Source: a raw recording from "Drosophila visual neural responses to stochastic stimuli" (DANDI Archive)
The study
The authors image motion-detection neurons in the optic lobe of living fruit flies by two-photon microscopy during visual stimulation. They alter ion channel expression in single cell types to ask how input timing relates to the speed tuning of motion detection. T4 (light edges) and T5 (dark edges) are direction-selective cells.

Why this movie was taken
It is one recording of many, not chosen for what it shows. Going by its label, this female is a genetic control carrying a slo overexpression transgene with no target cell type. T4 and T5 express GCaMP6f (brighter when calcium rises). Left: fluorescence, fixed contrast. Right: dF/F against each pixel's 25th percentile in this clip, dim pixels damped, -55% (black) to +438.4% (white). The clip covers 0-59.69 s, the first 780 of 12762 raw frames, averaged by 4 (195 frames, about 0.31 s each, assuming 13 Hz; the series header says 3 Hz). The session included isolated bars, but stimulus identity and times in this clip are not stored. Stored frames appear motion-corrected; black margins and jumps may remain. Stripes or uniform flicker are probably stray stimulus light. No bleaching correction; scale unknown; the view may be rotated or mirrored.

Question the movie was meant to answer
When and where, if at all, does calcium change in T4 and T5 of this control fly during the session?

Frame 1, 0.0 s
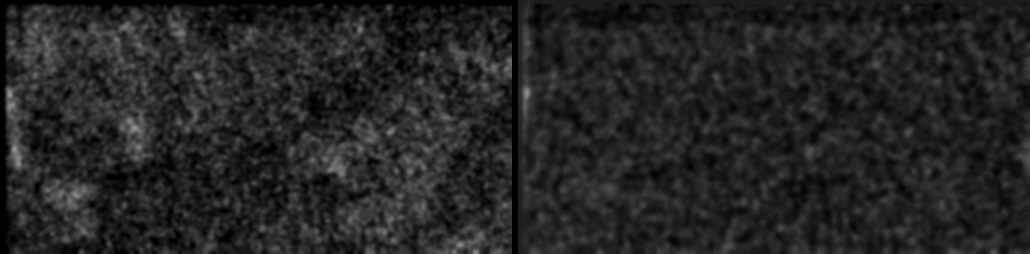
T4 and T5 neurons are the fly's first strongly direction-selective cells for light and dark edges, and here they are at or close to resting calcium. From other work, T4 dendrites in the medulla and T5 dendrites in the lobula compare inputs from neighbouring points in visual space that arrive with different delays. The right order of arrival depolarises the cell, calcium channels open, and the axon terminals release transmitter in the lobula plate, where each of four layers serves one direction of motion. GCaMP6f reports that calcium.

The study asks whether ion channels in the input cells set those delays and hence speed tuning. *slo* encodes a BK-type potassium channel, opened by calcium and depolarisation, but with no target cell type the transgene should be largely silent here, so this fly should show near-normal responses.

GCaMP6f fluorescence is dim and diffuse, with a few brighter patches that are probably dense T4/T5 neurites or terminals; the layers cannot be assigned from this frame. Those patches do not stand out in dF/F, so their brightness mostly reflects indicator density and resting calcium rather than a response. The dF/F grain, including in the close-up, looks like photon noise, and the bright sliver at the margin probably comes from motion correction.

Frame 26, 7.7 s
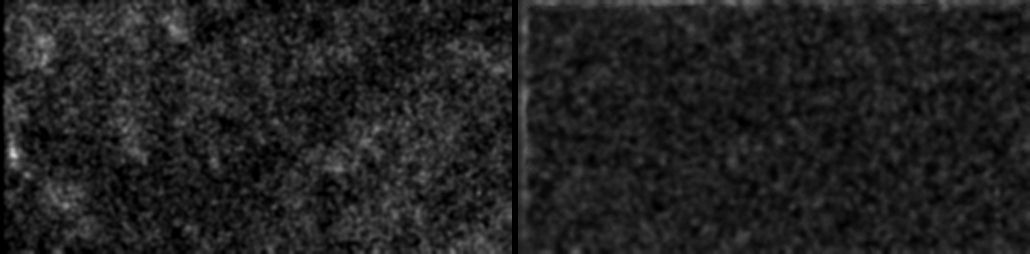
T4 and T5 show a few weak, local calcium rises in the first three seconds, then rest. At 0.3–0.6 s neurites at one corner brighten briefly, to about 100% dF/F in a small patch. At 1.5 s a dense neurite patch curving over a small dark profile jumps to about 70%, the clearest rise of this interval. It then sinks slowly, with a small bump at 2.5 s, and is near baseline by 3.4 s. A smaller patch across the field joins at 2.2–2.5 s and has mostly faded by 2.8 s. The sites do not rise together, so a single shift of the brain in depth explains them poorly.

Small groups of T4/T5 cells probably depolarised at different moments while the rest stayed quiet, as expected when only some cells match a stimulus in place and direction. The dense patch outlasts one GCaMP6f decay, so calcium entry there was probably repeated or prolonged. The rises are small, though, and a repeat in the same patches would make the case stronger.

By 7.7 s dF/F is flat across the neuropil, and the bright margins come from motion correction, so nothing sustained is under way.

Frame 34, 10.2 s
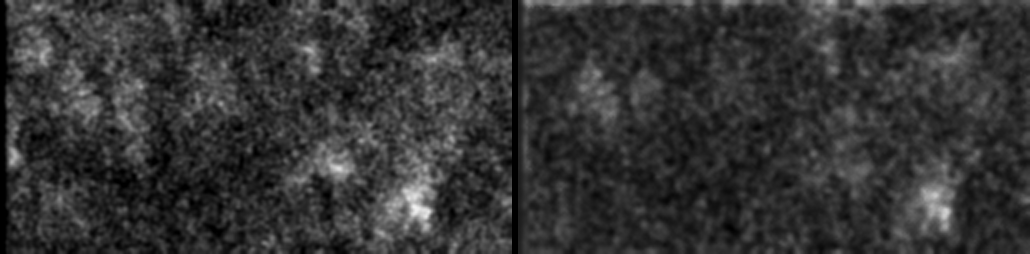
Several groups of T4/T5 neurites now take up calcium, the first strong response of this clip. The cells stay at rest until about 8.6 s. A faint patch rises at 8.9 s, others join by 9.2 s, and by 9.8 s the strongest group stands far above the dF/F noise. It is still bright at 10.2 s, at over 200% dF/F, so calcium entry is probably continuing or repeating rather than ending in one brief pulse.

The response is selective: some dense patches barely change while others brighten. Between 9.2 and 10.2 s the strongest focus also shifts slightly sideways while a dense patch beside it stays in place, which whole-brain movement would not readily explain. T4/T5 arbors are retinotopic, so an edge or bar crossing the eye may be recruiting neighbouring cells in turn. The whole background also brightens from about 8 s, including where there is little indicator, as stray stimulus light would. The screen was therefore probably growing lighter, although neither cell type nor preferred direction can be read here. Responses like these would fit a control whose *slo* transgene is silent, but do not test it.

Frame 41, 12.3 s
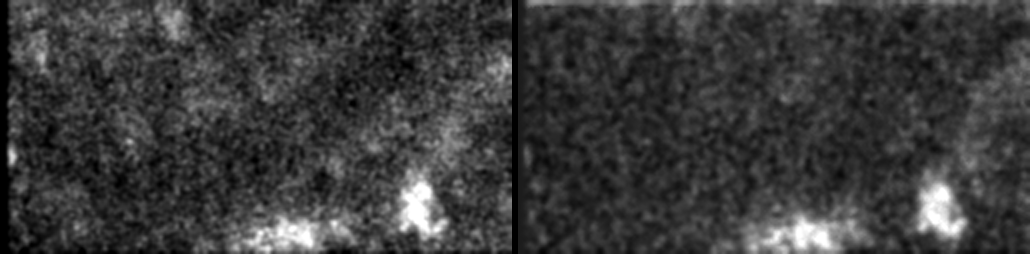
T4/T5 activity now takes two forms: one group holds high calcium while another wave of calcium entry passes through the neuropil. The scattered groups seen at 10.2 s fade by about 10.8 s, as brief influxes should. The strongest focus stops shifting and brightens in place, keeping the same compact outline through 12.3 s. That outlasts the usual GCaMP6f decay, so its cells are probably still being driven, or recovering unusually slowly.

Meanwhile calcium rises at the far corner of the neuropil by 11.1 s, spreads weakly along the same edge by 11.7 s, and reaches a bright patch nearer the sustained group by 12.3 s. Such ordered recruitment fits a moving feature driving retinotopic neighbours in turn, though the stimulus is unknown. A faint oblique band leading from the sustained group may be neurites of one layer, weakly active.

A previously dense patch nearby also dims, so some shift in depth cannot be excluded, though it would not easily produce this sequence.

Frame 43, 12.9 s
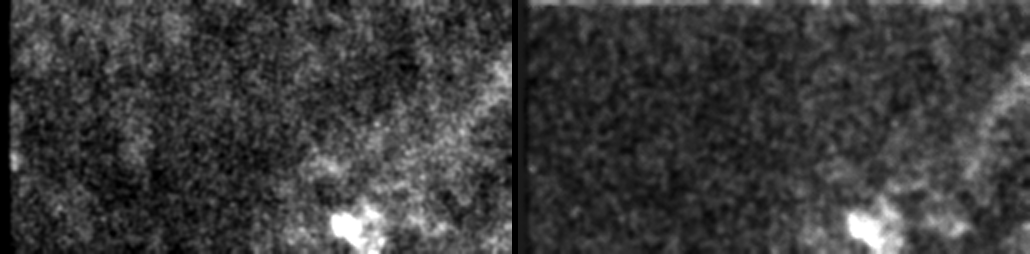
The wave of calcium entry moves on to a new group of T4/T5 neurites, while the group that had held its calcium lets go. By 12.6 s a compact patch between the two earlier active groups jumps to the strongest signal in the field, and it stays bright, though slightly smaller, at 12.9 s. The edge patch fades as this neighbour rises, and a remnant of it stays in place, so calcium has passed to other neurites rather than one bright structure sliding. Fainter activity also spreads well inward at 12.6 s, which makes this the widest recruitment so far. This extends the ordered recruitment and fits a moving feature driving retinotopic neighbours in turn, though the stimulus remains unknown.

The sustained group loses about a third of its signal by 12.6 s and two thirds by 12.9 s. That is an ordinary pace for GCaMP6f, whose half-decay in other neurons is about 0.3 s (from values in PMC5138832). Unusually slow recovery is therefore unlikely, and its cells were probably being driven until about 12.3 s. The oblique band stays moderately active throughout, and most of the remaining neuropil is near rest by 12.9 s.

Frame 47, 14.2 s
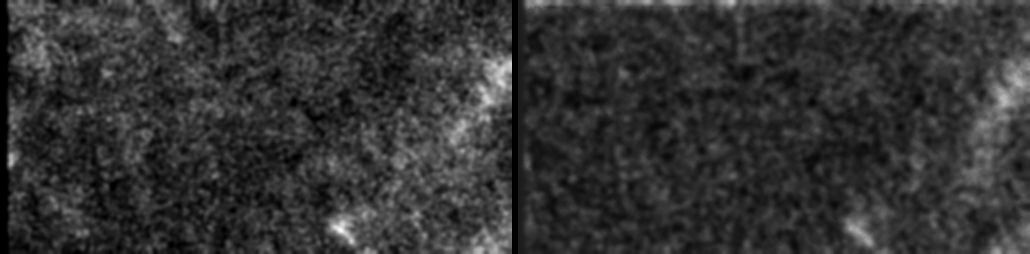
The strongest T4/T5 group now gives up its calcium, and activity builds instead in the oblique band beside it. The outer neurites of the group drop out by 13.2 s while its core fades more slowly, to about half by 13.5 s, so calcium entry has probably stopped in most of its cells. The core then brightens again at 13.8 s, by roughly a fifth, before falling by 14.2 s. A few of its cells were probably driven a second time, though the rebound is short.

The band strengthens from 13.5 s and by 13.8 s resolves into bright spots, perhaps separate terminals or neurite clusters along one layer. At 14.2 s it is smoother but still raised. Because the core and the band peak together, they may share the same drive. A thin streak of neurites between the two sites is briefly active at 13.2–13.5 s. That order could reflect a moving feature recruiting new cells, but the overlapping timing makes a single travelling wave less certain than before. The rest of the neuropil stays near rest.

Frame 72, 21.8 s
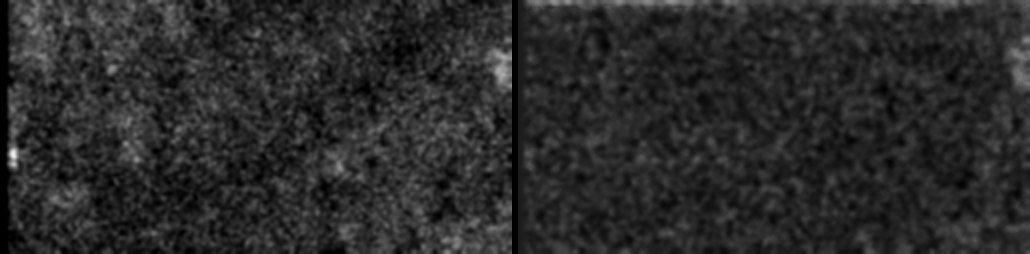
T4 and T5 return to near resting calcium, ending the burst that began at about 8.9 s. By 15.4 s the oblique band has lost most of its signal and the compact remnant has vanished, so calcium entry has probably stopped at both sites and pumps have cleared what was left. Both decline within about 1.2 s, in line with ordinary GCaMP6f decay, so the band was not held active for long.

The background nevertheless stays about a quarter above its level at 5–8 s. It is raised by nearly the same amount in dim and in dense tissue, as stray stimulus light would be, so the screen probably remains lit while the cells themselves rest. T4 and T5 signal moving edges rather than steady brightness, which fits this quiet.

Only weak activity follows. Neurites along the band's former course rise faintly at 16.6 s, and a small spot lower down does so at 19.4 s, largely gone by 20.6 s. Both barely exceed the noise and are not clear responses. A patch at the band's outer end stays modestly raised and still stands out at 21.8 s. It may be weakly driven, but it lies at the field edge, where residual motion could also change its brightness.

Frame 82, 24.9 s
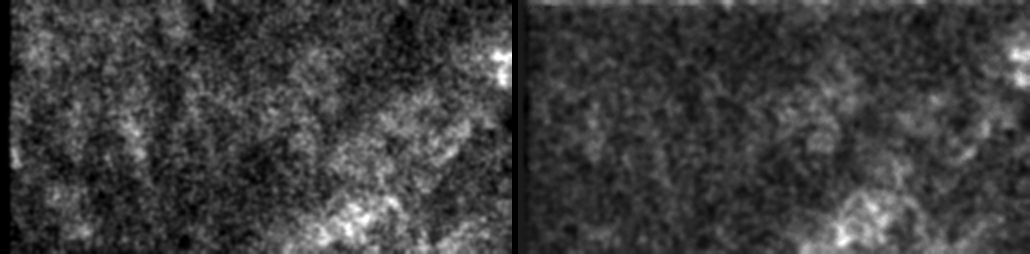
T4 and T5 begin a second burst, with calcium entry passing from one side of the neuropil to the other in about 1.2 s. Most cells stay at rest through 23.1 s, apart from a thin oblique neurite near one corner, weakly raised from 22.2 s. A spot at the opposite side margin appears at 23.4 s. At 23.7 s a compact group in that side's corner jumps to over 400% dF/F, the strongest signal of this burst, with haze around it. It halves by 24.0 s as fainter patches rise further in, and an elongated group beyond them peaks at 24.3 s. By 24.9 s that group has fallen to about a third, while a much larger set of neurites across the opposite half is active, strongest in a dense cluster at its lower edge.

This order fits a moving edge or bar driving retinotopic neighbours in turn. It also repeats the route of the first burst, which went from the same corner (11.1–11.4 s) to the lower-edge neurites (12.3–12.9 s), so a feature probably crossed in the same direction again, though the stimulus is not recorded. The late, broad rise probably means many cells were driven together. The patch at the outer edge brightened before the wave arrived, so it may be driven separately or reflect residual motion.

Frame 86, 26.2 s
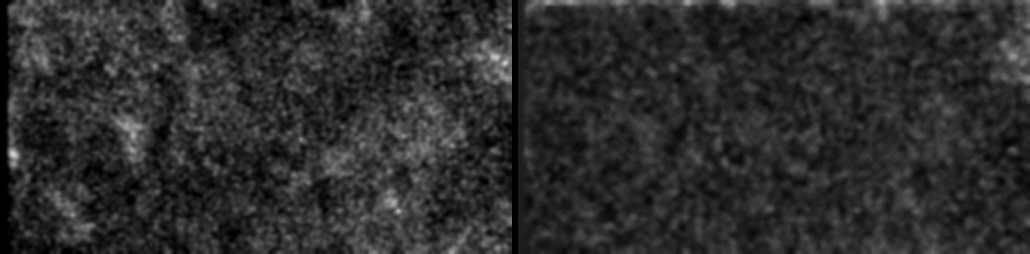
T4 and T5 clear their calcium and the second burst ends about two and a half seconds after it began. The dense cluster loses more than half of its signal between 24.9 and 25.2 s, while two compact groups just beyond it, away from where the wave began, become the strongest sites inside the neuropil. They may be the last retinotopic neighbours recruited by a moving feature. Both fade in place from 25.5 s and are near baseline by 26.2 s, as expected when calcium entry stops and pumps take over. A half-time near 0.3 s is ordinary for GCaMP6f, so calcium clearance alone can explain both the cluster and the later groups.

On the opposite side, a dense forked neurite patch and a thin process below it are weakly raised from 25.2 to 25.8 s, then fade. They may be driven separately, since they fall outside the wave's order. The outer-edge patch stays raised until 25.8 s and dims by 26.2 s, outlasting the wave, so its cause remains uncertain.

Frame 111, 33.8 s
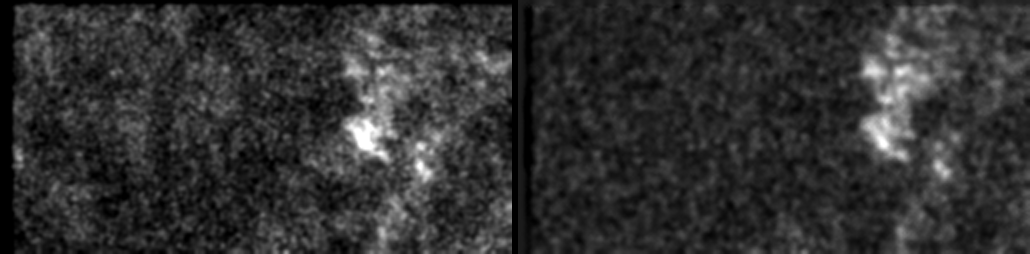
T4 and T5 rest for over six seconds, then a third burst begins, with many neurites on one side of the neuropil taking up calcium together. The outer-edge patch is back to baseline by about 27.4 s. A different spot on that edge flickers at 27.1 s and again at 28.9–29.2 s, and a corner rises weakly at 32.6–33.2 s, all too near the margin to interpret. The diffuse background also falls to its early level by 28.6 s and climbs again from about 32.5 s. Stray stimulus light would do this, so the screen probably darkened after the second burst and is now brightening.

At 33.5 s a faint haze of activity appears near the outer edge. By 33.8 s an irregular strip of neurites further in is strongly active, with a dense cluster midway along it and smaller spots continuing below, while the opposite half stays at rest. The strip lies in the half where the second wave ended. The step from outer haze to strip is a first hint that recruitment runs inward, as a long edge or bar driving rows of retinotopic neighbours would produce.

The image margins shift from 32.6 s, so brain movement may contribute, but it would hardly raise one half so strongly and leave the other flat.

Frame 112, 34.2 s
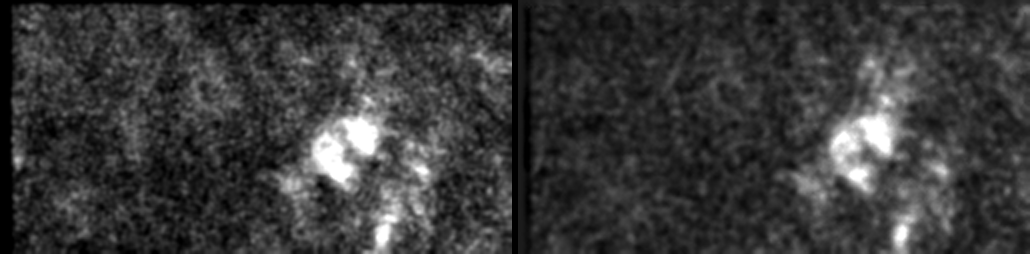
T4 and T5 calcium entry moves inward from the strip, giving the third burst a clearer direction. The dense cluster midway along the strip stays in place and brightens to the top of the dF/F range, while a second compact group beside it, on the inner side, jumps from near baseline to over 300%. A fainter patch rises further in still, and a spot lower along the strip strengthens. Meanwhile the strip's far end loses about two fifths of its signal and the haze outside it weakens.

Because the cluster holds its position as new neighbours light up, recruitment explains this better than one bright structure sliding. A moving edge or bar driving retinotopic neighbours in turn would fit, and the inward spread runs roughly opposite to the second wave, though the stimulus is unknown. The far end's decline within 0.3 s is no faster than GCaMP6f usually decays, so its cells have probably stopped taking up calcium. The opposite half remains at rest, so the drive is still local.

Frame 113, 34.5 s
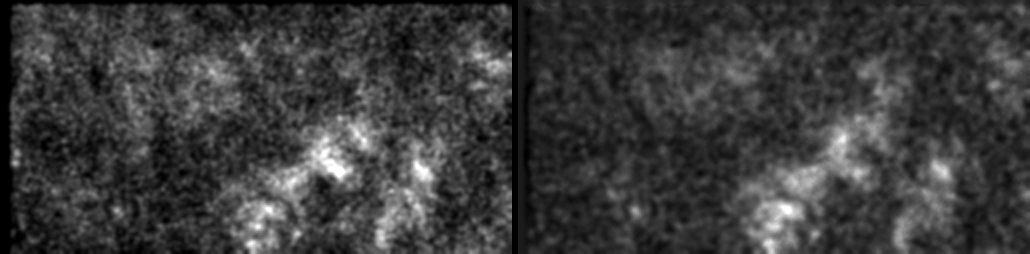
The third burst keeps moving inward: T4/T5 calcium leaves the neurites recruited first and rises in the next ones along. The patch that was faint at 34.2 s strengthens, and a group further in, near the lower edge of the neuropil, climbs from near baseline to over 300% dF/F, now the strongest site. The midway cluster loses more than half of its signal, while the inner group beside it keeps about two thirds at the same spots. With these positions unchanged, successive recruitment explains the shift better than tissue movement, and it supports a moving feature driving retinotopic neighbours in turn, though the stimulus remains unknown.

The fading cells have probably stopped taking up calcium: losing about half in 0.3 s is what GCaMP6f shows when entry ends. An outer group stays active, so the wave is not the only drive. It lies at about the place where the sustained group of the first burst sat, so these cells may again be receiving a longer drive than their neighbours. A faint haze in the opposite half barely exceeds noise.

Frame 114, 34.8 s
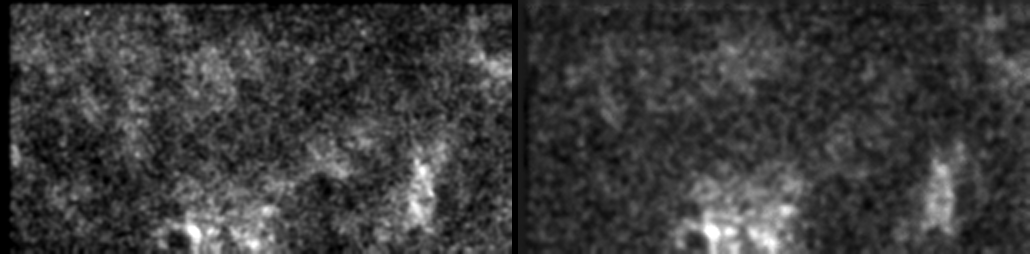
The third burst advances another step inward, and T4/T5 calcium entry now crosses the middle of the field along the lower edge of the neuropil. A new group just beyond the previous front rises from near baseline to become the strongest site, curving around a small dark profile that may be an unlabelled process or trachea. The inner group first active at 34.5 s stays raised, with its brightest spot in the same place, while the patch behind it fades to a faint remnant. With that spot fixed, this is again recruitment rather than tissue sliding, and three successive steps in one direction strengthen the case for a moving feature, though the stimulus remains unknown.

The outer group does not follow the wave. It remains active as a narrow, elongated patch although its neighbours have cleared, so its cells are probably driven separately, perhaps by another feature or as a different T4/T5 subtype. The rest of the opposite half shows only weak haze.

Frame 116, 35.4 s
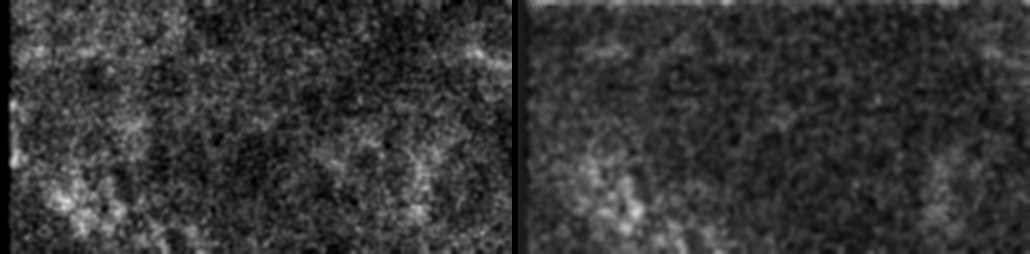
The third burst completes its passage across the neuropil and weakens, as T4/T5 calcium entry reaches the side opposite where it began. By 35.1 s neurites surround the small dark profile in a nearly closed, very bright ring, and several compact spots light up just beyond it, while the group behind has mostly cleared. The dark profile stays in place as the active neurites around it change, so this is again recruitment rather than tissue sliding. By 35.4 s the ring has lost more than half of its signal, and the clustered patch further along is the most active site, though it too is already declining.

The crossing takes about 1.5 s from the strip at 33.8 s, in one consistent direction, which fits a moving feature driving retinotopic neighbours in turn; the stimulus remains unknown. The ring's loss is in the ordinary range for GCaMP6f once calcium entry stops, so no shift in depth is needed to explain it. The separate outer group fades more gradually in place, by about two fifths in the same step, so its drive may taper off rather than stop.

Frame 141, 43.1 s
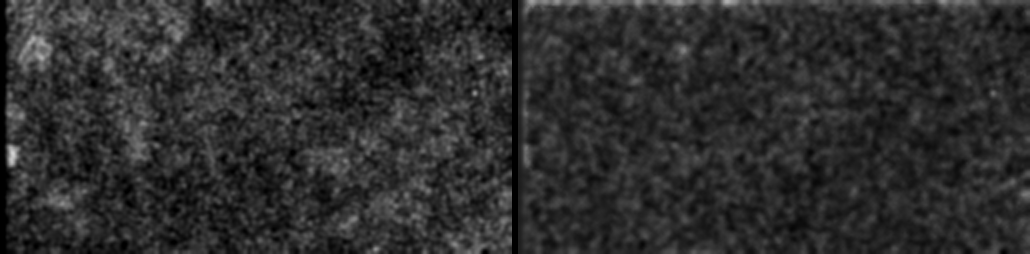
T4 and T5 clear the calcium left from the third burst, then show a short cluster of weak, scattered responses before resting. The patch where the wave ended and the fading outer group are both near baseline by 36.3–36.6 s, about a second later. That is ordinary GCaMP6f decay once calcium entry stops, so neither site was held active after the feature, if there was one, had passed.

From 37.2 s single small sites light up in several places: a spot at the margin where the wave had ended (37.2–37.5 s), a patch near the outer corner (rising from 37.8 s, about 180% dF/F at 38.2 s), and at 38.5 s a compact mid-field spot above 200% together with a patch at the lower edge. The lower-edge patch stays raised until about 39.4 s, the others fade by 39.7 s, and only faint signal is left at 40.6 s. Because the spots are compact and peak at different times, local calcium entry is likelier than a change in depth. They do not recruit neighbours in order, so this is not another wave.

The background stays evenly raised after the burst, as it did after the first, so the screen was probably still lit. By 43.1 s dF/F shows no active site, which fits intermittent drive, though the stimulus timing is unknown.

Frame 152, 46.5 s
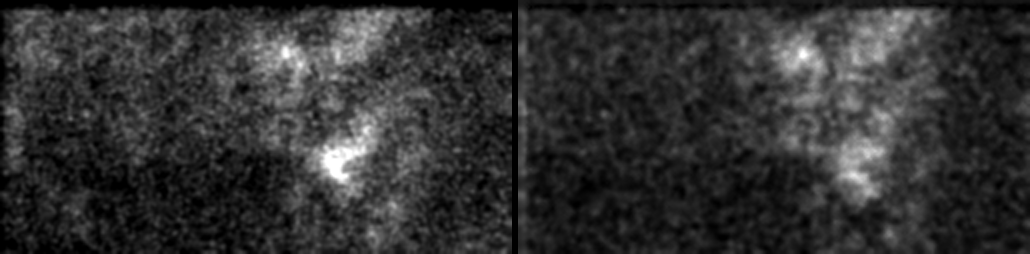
T4 and T5 rest until about 45.8 s, then begin a fourth burst on the side where the third one began, and it is already moving inward. At 46.2 s groups near one margin in that half reach 150–170% dF/F, along with an arc of neurites below them and a weaker patch further in. By 46.5 s those first groups are fading, the patch further in has doubled to nearly 280%, and a dense cluster toward the opposite margin joins, so a broad strip across the middle is active. The cluster is brightest in fluorescence but not in dF/F, probably because its indicator is denser or its resting calcium higher.

The change over these 0.3 s runs the same way as the third wave, and a long edge or bar driving rows of retinotopic neighbours would produce it, though the stimulus remains unknown. The image margins shift again, and one averaged raw frame at 46.5 s seems displaced, dimming the lower part and the outer side, so their quiet there is not reliable. Displacement cannot explain a several-fold dF/F rise confined to the strip, making calcium entry the likelier main cause.

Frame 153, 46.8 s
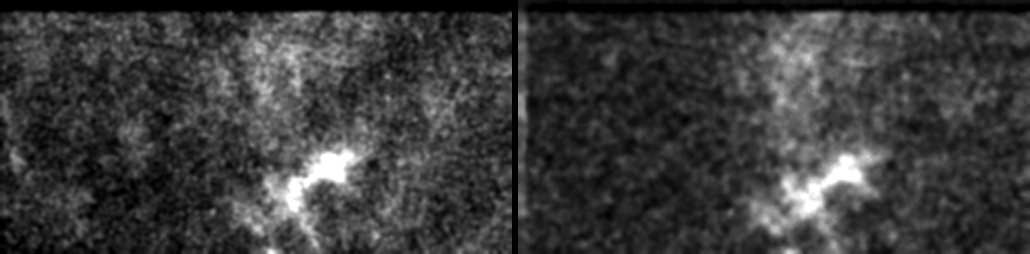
T4 and T5 calcium entry now concentrates at the lower end of the strip and spreads sideways from it, a second step in the same direction for the fourth burst. The dense cluster there stays at about the same place, and its upper part climbs to the top of the dF/F range. Beside it, neurites that were near baseline at 46.5 s join to form a continuous oblique band, with weaker patches beyond reaching the lower edge of the neuropil.

Near the opposite margin, the compact groups soften into a diffuse haze. The groups on the side away from the new recruitment have lost about half of their signal, so activity shifts the same way at both ends of the strip. A long moving edge or bar driving retinotopic neighbours in turn would fit, and the direction again matches the third wave, though the stimulus remains unknown.

The margins shift slightly, and a depth change may add to the sudden brightness and fading, but it would not readily light dark neurites beside a cluster that stays in place.

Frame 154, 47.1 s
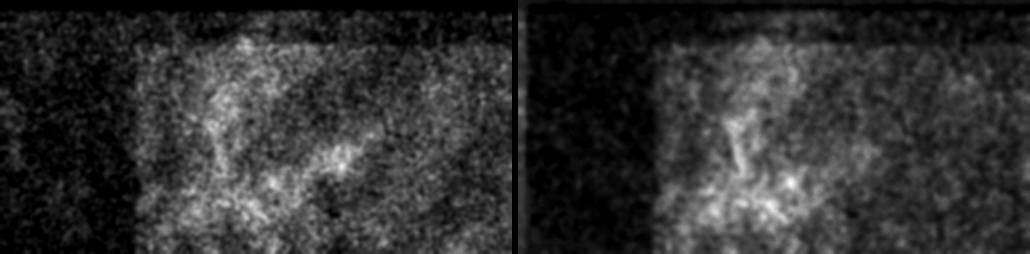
T4/T5 calcium entry probably moves on in the direction hinted at by 46.8 s, but a large brain displacement makes this step hard to trust. The dense cluster loses most of its dF/F signal, though its fluorescence still marks about the same place. Modest calcium signals now lie beyond it, on the side where the oblique band had spread: a thin process with a broader upper end, and several small spots toward the lower edge of the neuropil. The process could be an axon or a neurite bundle leading to nearby arbors, but the frame does not show their connection.

Onward recruitment of retinotopic neighbours would fit. However, the sharply bounded dim margins show that some averaged raw frames were shifted far, so their loss of signal is not calcium clearance. The same displacement could smear the cluster, contribute to its fast drop, or bring another depth into view. The opposite side shows only weak signal. Frames with settled margins are needed before calling this a wave.

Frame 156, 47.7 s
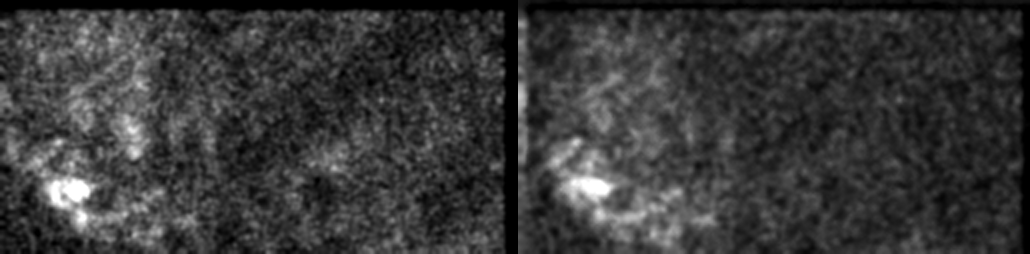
T4/T5 calcium entry has now reached the far side of the neuropil, which supports a fourth wave travelling in the same direction as the third. With the margins largely settled, the dense central cluster is back at its former position and near baseline in dF/F, so its calcium has cleared. A compact group near the far edge reaches about 400% dF/F, while a curved chain of weaker neurites trails along the lower edge. The chain was about twice as bright at 47.4 s, so its cells are probably clearing calcium after their own turn.

The passage takes about 1.5 s from the first activity at 46.2 s, close to the third wave's crossing time, which fits a moving feature driving retinotopic neighbours in turn, though the stimulus remains unknown. The intermediate steps stay uncertain: at 47.4 s active neurites lie at the lower edge, but displaced raw frames still blank the region beyond, so the far group's onset cannot be timed. The thin process seen at 47.1 s does not reappear at its site, so its position and shape may have come from the displacement.

